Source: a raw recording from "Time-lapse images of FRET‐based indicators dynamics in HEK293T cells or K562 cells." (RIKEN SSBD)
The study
Clustered protocadherins are cell-surface adhesion proteins involved in neuronal self-recognition. The authors test FRET-based indicators of protocadherin binding between cells. Two separately transfected populations of live human HEK293T cells were mixed and imaged 24 h later: one expresses mouse protocadherin γB2 with the donor mTurquoise2 in extracellular domain EC1, the other γB2 with the acceptor Venus in EC5. Both lack the intracellular domain.

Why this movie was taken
It is one of a set of acceptor-photobleaching tests comparing original with optimized linkers and matched with mismatched protocadherin pairs; this is a matched pair with optimized linkers. Confocal close-up (60x, one plane) of one contact, 27.6 x 7.2 µm. Top, cyan: donor (405 nm excitation). Bottom, yellow: acceptor excited directly at 515 nm, not a FRET channel. 60 frames, about 1.04 s apart, 0 to 61.3 s. Between frames 10 (9.2 s) and 11 (10.4 s), a 515 nm pulse was aimed at an undrawn circle 2.8 µm wide, about 24% from the left and 42% from the top of each panel. Smoothed and enlarged, with fixed contrast per channel; no drift or fading correction; brightest pixels saturate.

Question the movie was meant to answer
Does donor signal in the targeted spot change after acceptor bleaching, as a test for FRET at this contact?

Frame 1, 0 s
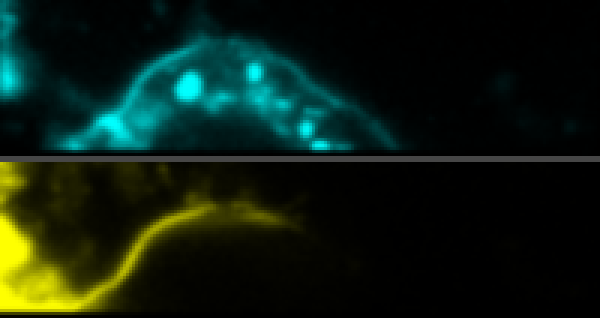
Two HEK293T cells are holding each other through protocadherin γB2. The domed cell carries γB2 with mTurquoise2 in EC1, and its neighbour carries γB2 with Venus in EC5. In other work, matching clustered protocadherins pair head to tail through EC1-EC4 across the gap between cells, with EC1 against the partner's EC4 (PMC5106212), while cis contacts near the membrane help link these pairs into zipper-like arrays. Antiparallel binding should bring one molecule's EC1 close to its partner's EC5, allowing mTurquoise2 to pass energy to Venus.

The contact is already established: a thin mTurquoise2 line and a thin Venus line follow the same curve up the dome's flank and over its crest. Venus is weaker at and beyond the crest and ends about 3 µm down the far side, whereas the donor membrane continues, apparently unpartnered. The bright donor bodies inside the dome have no Venus counterpart, so they are probably γB2 in secretory or endolysosomal compartments, unable to report binding. The strong Venus signal at the lower left belongs to the acceptor cell or a neighbour expressing it.

Matching lines show that the proteins share a junction, but not that they lie within the roughly 10 nm FRET needs. The coming pulse will destroy Venus on the contact's flank; if FRET is occurring, mTurquoise2 should brighten there. This frame is the unbleached baseline.

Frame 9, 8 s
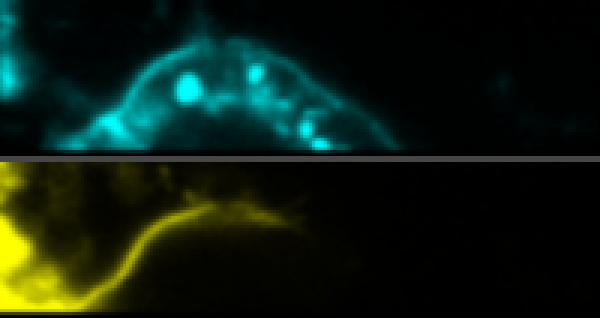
The junction holds steady just before the pulse: over 8 s the mTurquoise2 and Venus lines keep the same course up the flank, the donor constant to within 2% and Venus fading only about 5%, and Venus still gives out about 3 µm past the crest. The cells are therefore neither peeling apart nor visibly extending their contact. γB2 evidently keeps its place here without its intracellular domain, consistent with ectodomain-mediated adhesion. A steady line does not mean fixed molecules, though, since γB2 could be exchanging within it unseen. How Venus refills the bleached gap, if it does, will speak to that.

Inside the donor cell, the γB2-filled bodies only jostle by a fraction of their width, with no directed transport, so most are probably tethered or crowded. The largest sits beside the target, so even small shifts could contaminate a donor reading there. Otherwise, this quiet baseline makes an abrupt change confined to the flank easier to attribute to the pulse.

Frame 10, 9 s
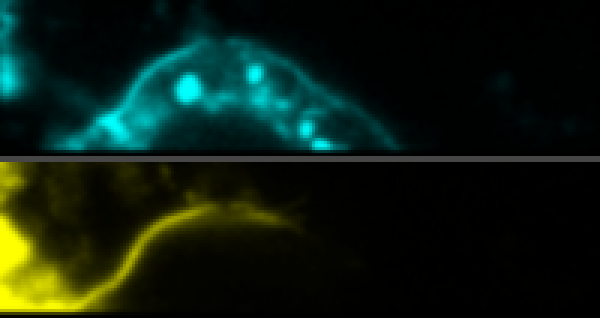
The junction does not visibly change in the last second before the pulse. The mTurquoise2 and Venus lines still run together up the flank, and the γB2-filled bodies inside the donor cell stay put apart from slight jitter. Any energy transfer at this contact therefore appears to be at a steady level, with no sign of γB2 gathering at or leaving the target.

The donor line probably mixes γB2 bound across the gap with unbound molecules, and only donors close to Venus could brighten when it is destroyed, so even efficient FRET in bound pairs might give a modest rise. The cell also offers its own comparisons: the donor membrane farther down the far side, past the end of the Venus line, and the untargeted contact should not jump at the pulse, although γB2 diffusing out of the target could later blur the second comparison.

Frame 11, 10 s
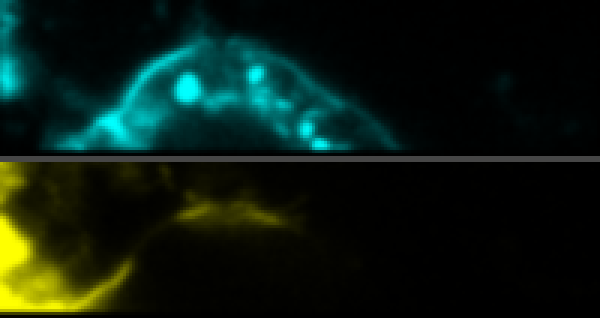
The pulse has destroyed about 89% of the Venus on the flank, and mTurquoise2 there now shines about 27% brighter, as expected if γB2 pairs across the gap had been passing energy from donor to acceptor. The Venus gap spans about 3.4 µm of contact, with a faint trace left inside it. The donor line stays continuous and strengthens along the same stretch, while the untargeted contact below and the donor membrane on the far side change by no more than about 2%. The cells have not separated: bleaching silences the Venus chromophore, but the γB2 carrying it is probably still bound.

The rise suggests that EC1 of one γB2 lies close to EC5 of its partner, as the antiparallel model predicts, and corresponds to at least about 20% of the donor signal there having been quenched. The steady untargeted membrane argues against a focus shift. The pulse itself could still contribute, because bleached YFPs can convert to a shorter-wavelength emitter and 10-15% photoactivation of CFP and Cerulean by YFP excitation has been reported (PMC3072413); mismatched pairs and donor-only cells test this. The gap's fairly sharp ends show that little unbleached γB2 has entered yet, so exchange is not fast enough to refill it within about a second.

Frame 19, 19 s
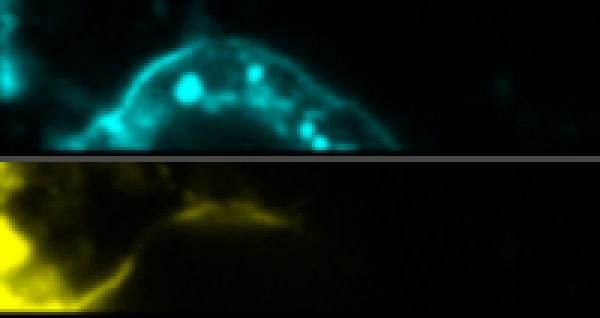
The bleached stretch of the junction is hardly refilling. Venus on the flank rose from about 11% to 13% of its starting level within some 3 s of the pulse and then stopped, so at 9 s after it the flank still holds only the same dim thread the pulse left behind. Single-pass receptors in living plasma membrane diffuse at roughly 0.2-0.4 µm²/s (PMC5579168), which would refill a gap this wide to about half within some 10 s, so most γB2 here is probably held in place by partners across the gap and by cis neighbours, without needing its intracellular domain. The small return appears even at the middle of the gap, which suits Venus recovering from a reversible dark state at least as well as γB2 entering from the sides.

mTurquoise2 on the flank stays bright along the same smooth curve, 29% above its level before the pulse, with no fall back. That fits donors still paired with silenced acceptors, and argues against a brief flash artefact. The γB2-filled bodies and uncontacted membrane barely change, so the cells remain attached and steady.

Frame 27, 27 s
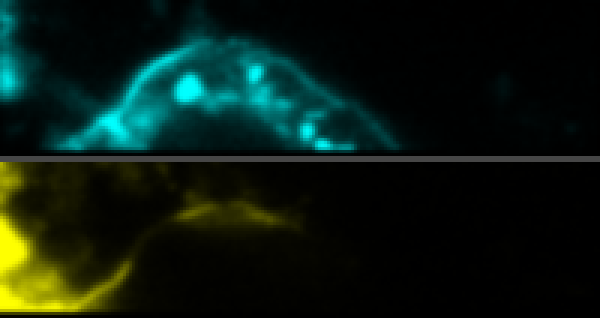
The junction keeps its bleached gap: 17 s after the pulse, the Venus thread across the flank is no brighter than at 19 s, and the edges with the unbleached lines on either side have not moved. If unbound γB2 were streaming in from the sides, these edges should soften and the gap fill inward. Most γB2 here is therefore probably locked into the adhesive lattice, with only a small fraction exchanging on this timescale. Venus elsewhere on the contact has faded by nearly 20% since the pulse began, mainly from imaging, but even allowing for that the gap shows no refilling since 19 s.

mTurquoise2 on the flank has not dimmed at all, staying about 30% above its level before the pulse, as expected while few fresh acceptors arrive to quench it again. The uncontacted donor membrane has lost only about 3-4%, so donor bleaching is slight. The γB2-filled bodies shift only fractionally, including the large one beside the target, and the cells stay attached.

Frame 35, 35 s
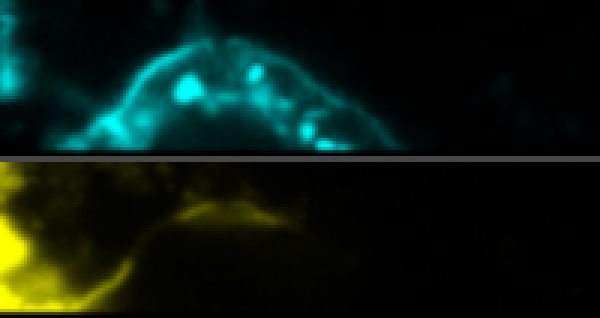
The junction still has not refilled: 25 s after the pulse, Venus on the flank remains a dim thread, with no gain since 27 s, and the unbleached line below still ends abruptly at the gap. The early return has thus levelled off, as expected if a small mobile or photorecovering fraction came back first and left a majority of γB2 held by its partners. This describes only the acceptor cell's γB2; donor exchange is hard to see here because no donor was bleached.

mTurquoise2 on the flank keeps its continuous, bright line, consistent with lasting loss of nearby acceptors. At the crest, the donor membrane flickers between dimmer and fuller without a trend, and is dim again at 35 s much as it was before the pulse, while Venus still spans it. The membrane there is probably tilted or just out of the focal plane, rather than losing adhesion. Inside the donor cell, the smaller γB2-filled compartments change shape slightly, while the large body near the target stays put.

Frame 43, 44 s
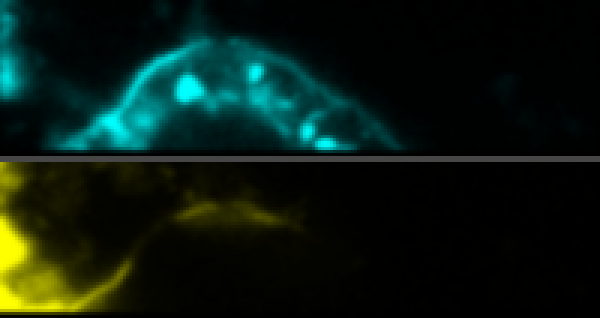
The junction keeps its γB2 in place. By 44 s, 34 s after the pulse, the Venus thread across the flank has not strengthened since 35 s: it sits at about 11% of its starting level, slipping down in step with the fading of the unbleached contact, and the end of the unbleached line below has not moved or spread. No detectable exchange has therefore filled the gap since the first few seconds, which fits most γB2 being held by its partners.

mTurquoise2 on the flank stays about 30% above its level before the pulse. With so few intact acceptors arriving, no re-quenching is expected, and none appears.

Inside the donor cell, the γB2-filled bodies largely hold their positions. One near the base becomes more compact, probably by reshaping or tilting in the plane, and the large body beside the target has not moved enough to explain the sustained flank signal.

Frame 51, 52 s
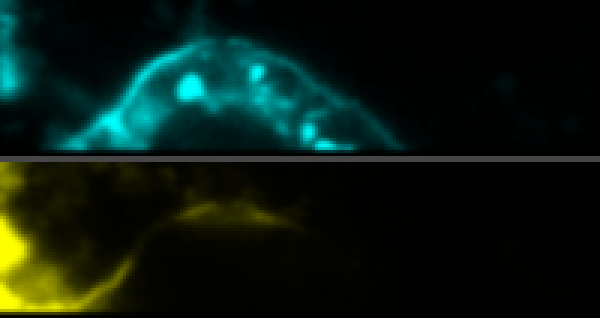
The junction still holds most of its γB2 in place 42 s after the pulse. The dim Venus thread across the flank gains nothing from 44 to 52 s, and the unbleached line below still stops at the same point. Venus at the crest is fainter, in step with the rest of the unbleached contact, which has lost about a quarter of its signal since before the pulse, mainly through repeated imaging. Such fading reduces the contrast with the gap even without new molecules entering it.

mTurquoise2 remains strong along the flank, about 30% above its starting level, so donors there show no return to quenching, consistent with few intact acceptors arriving. At the crest, the donor membrane stays dim and flickering, as it was before the pulse, which fits tilt or focus rather than lost adhesion. The γB2-filled bodies shift or reshape only slightly: the large one nudges about 0.1 µm away from the flank, so it cannot be sustaining the signal there.

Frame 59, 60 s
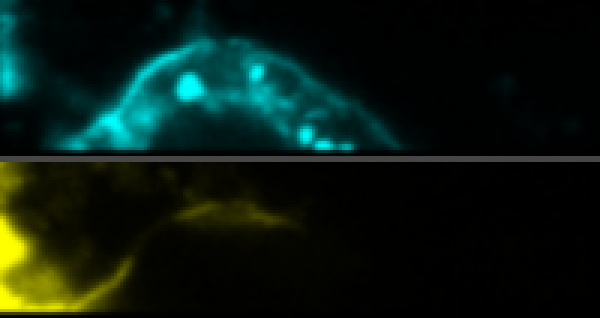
The junction still keeps most of its γB2 in place 50 s after the pulse. The Venus thread across the flank is no brighter than at 52 s, and the unbleached line below ends at the same point. The acceptor cell's γB2 therefore exchanges little within a minute, probably because trans partners and cis neighbours hold it, though reduced membrane mobility at a tight contact could add to this.

mTurquoise2 still marks the flank continuously and has not dimmed, remaining about 30% above its level before the pulse, so neither renewed quenching nor donor bleaching has eroded the rise. Just outside the gap, toward the crest, the donor has crept up to nearly 20% above its starting level while Venus there fades somewhat more than elsewhere; the membrane is probably reshaping, although a little bleached γB2 spreading outward could contribute. The lasting donor rise remains consistent with FRET between matched γB2, but mismatched pairs must show how much of it depends on binding.

Inside the donor cell, a smaller γB2 spot beside the body at the base stands out more clearly; it has come and gone through the movie, so the two are probably neighbours moving in and out of the plane.

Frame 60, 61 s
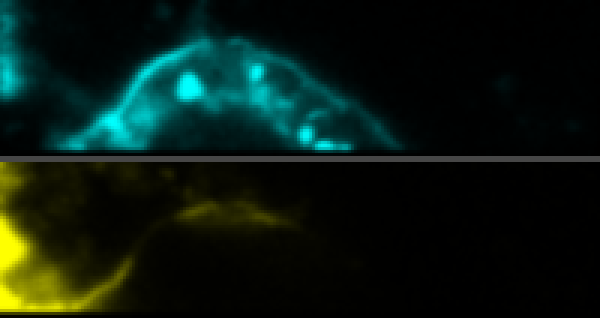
The junction does not visibly change in this last second. The acceptor cell's γB2 still leaves only a dim Venus thread across the flank 51 s after the pulse, while the donor cell's mTurquoise2 line there stays continuous and both cells remain attached. Across the movie, the abrupt donor rise of about 27% when Venus was destroyed, with no later return to quenching, fits matched γB2 pairs holding EC1 and EC5 close enough for FRET. The poor refilling fits γB2 being held mostly in place without its intracellular domain, probably by binding partners. One contact cannot show how much of the donor rise depends on matching.

Inside the donor cell, the small γB2 spot at the base is again partly merged with its larger neighbour, another turn in the same coming and going.

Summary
Two HEK293T cells adhere through matched γB2 ectodomains. In other work, clustered protocadherins pair head to tail across the gap (PMC5106212), which should bring EC1 mTurquoise2 near EC5 Venus. From 0 to 9 s the junction was steady, with both proteins following the donor cell's flank over its crest and Venus giving out about 3 µm beyond. By 10 s the pulse had destroyed about 89% of the Venus on the flank, and mTurquoise2 there had become about 27% brighter, while untargeted contact and uncontacted donor membrane changed by no more than about 2%. The cells stayed attached, since bleaching silences a chromophore without necessarily breaking the bond.

The dim Venus thread left in the gap gained only about 2% of the starting signal within 3 s, through Venus photorecovery or limited γB2 exchange, and then nothing beyond general fading up to 61 s, so most acceptor γB2 was probably held in place. The donor flank stayed about 30% above its starting level to the end, with no dimming. The donor cell's γB2-filled bodies only jostled and changed shape.

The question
Yes: donor signal in the targeted stretch rises by about 27% when the acceptor is bleached, and the rise persists for 51 s. The change coincides with Venus loss and follows the bleached flank, as FRET between paired γB2 predicts. Steady untargeted membrane argues against a focus shift.

As proof of FRET, the answer is only partial. Venus photoconversion could contribute, and CFP and Cerulean can brighten 10-15% under YFP excitation alone (PMC3072413). In sister recordings, three other optimized matched contacts rose by about 28-46% and two with the original linkers by about 15-18%, which fits better linkers but is too few for a firm comparison. Dependence on binding still needs mismatched and donor-only recordings.

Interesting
1. Acceptor γB2 refills poorly over 51 s despite lacking its intracellular domain. Trans and cis ectodomain contacts may immobilize it; the related γB4 without its intracellular domain forms ordered arrays between cells (PMC11830823). Confidence: moderate, since E-cadherin unable to bind still leaves about 31% immobile at junctions (PMC4728362). Test: compare recovery at contacts and free membrane, using cis- and trans-binding mutants.

2. The donor cell holds bright γB2 bodies without visible Venus. They may be secretory stores or endolysosomes. Confidence: high that they are there, low on identity. Internalized partner Venus could be missed, because acid dims Venus more than mTurquoise2. Test: organelle markers, surface-pulse labelling and raising luminal pH.

3. A faint donor-labelled spur, with weak Venus over it, rises from the crest on the acceptor cell's side and persists from 0 to 61 s. It could be a filopodium, a membrane fold or an adhesion-anchored tether. Confidence: low from one plane. Test: z-stacks with membrane and actin markers, and comparison with non-adhesive γB2.

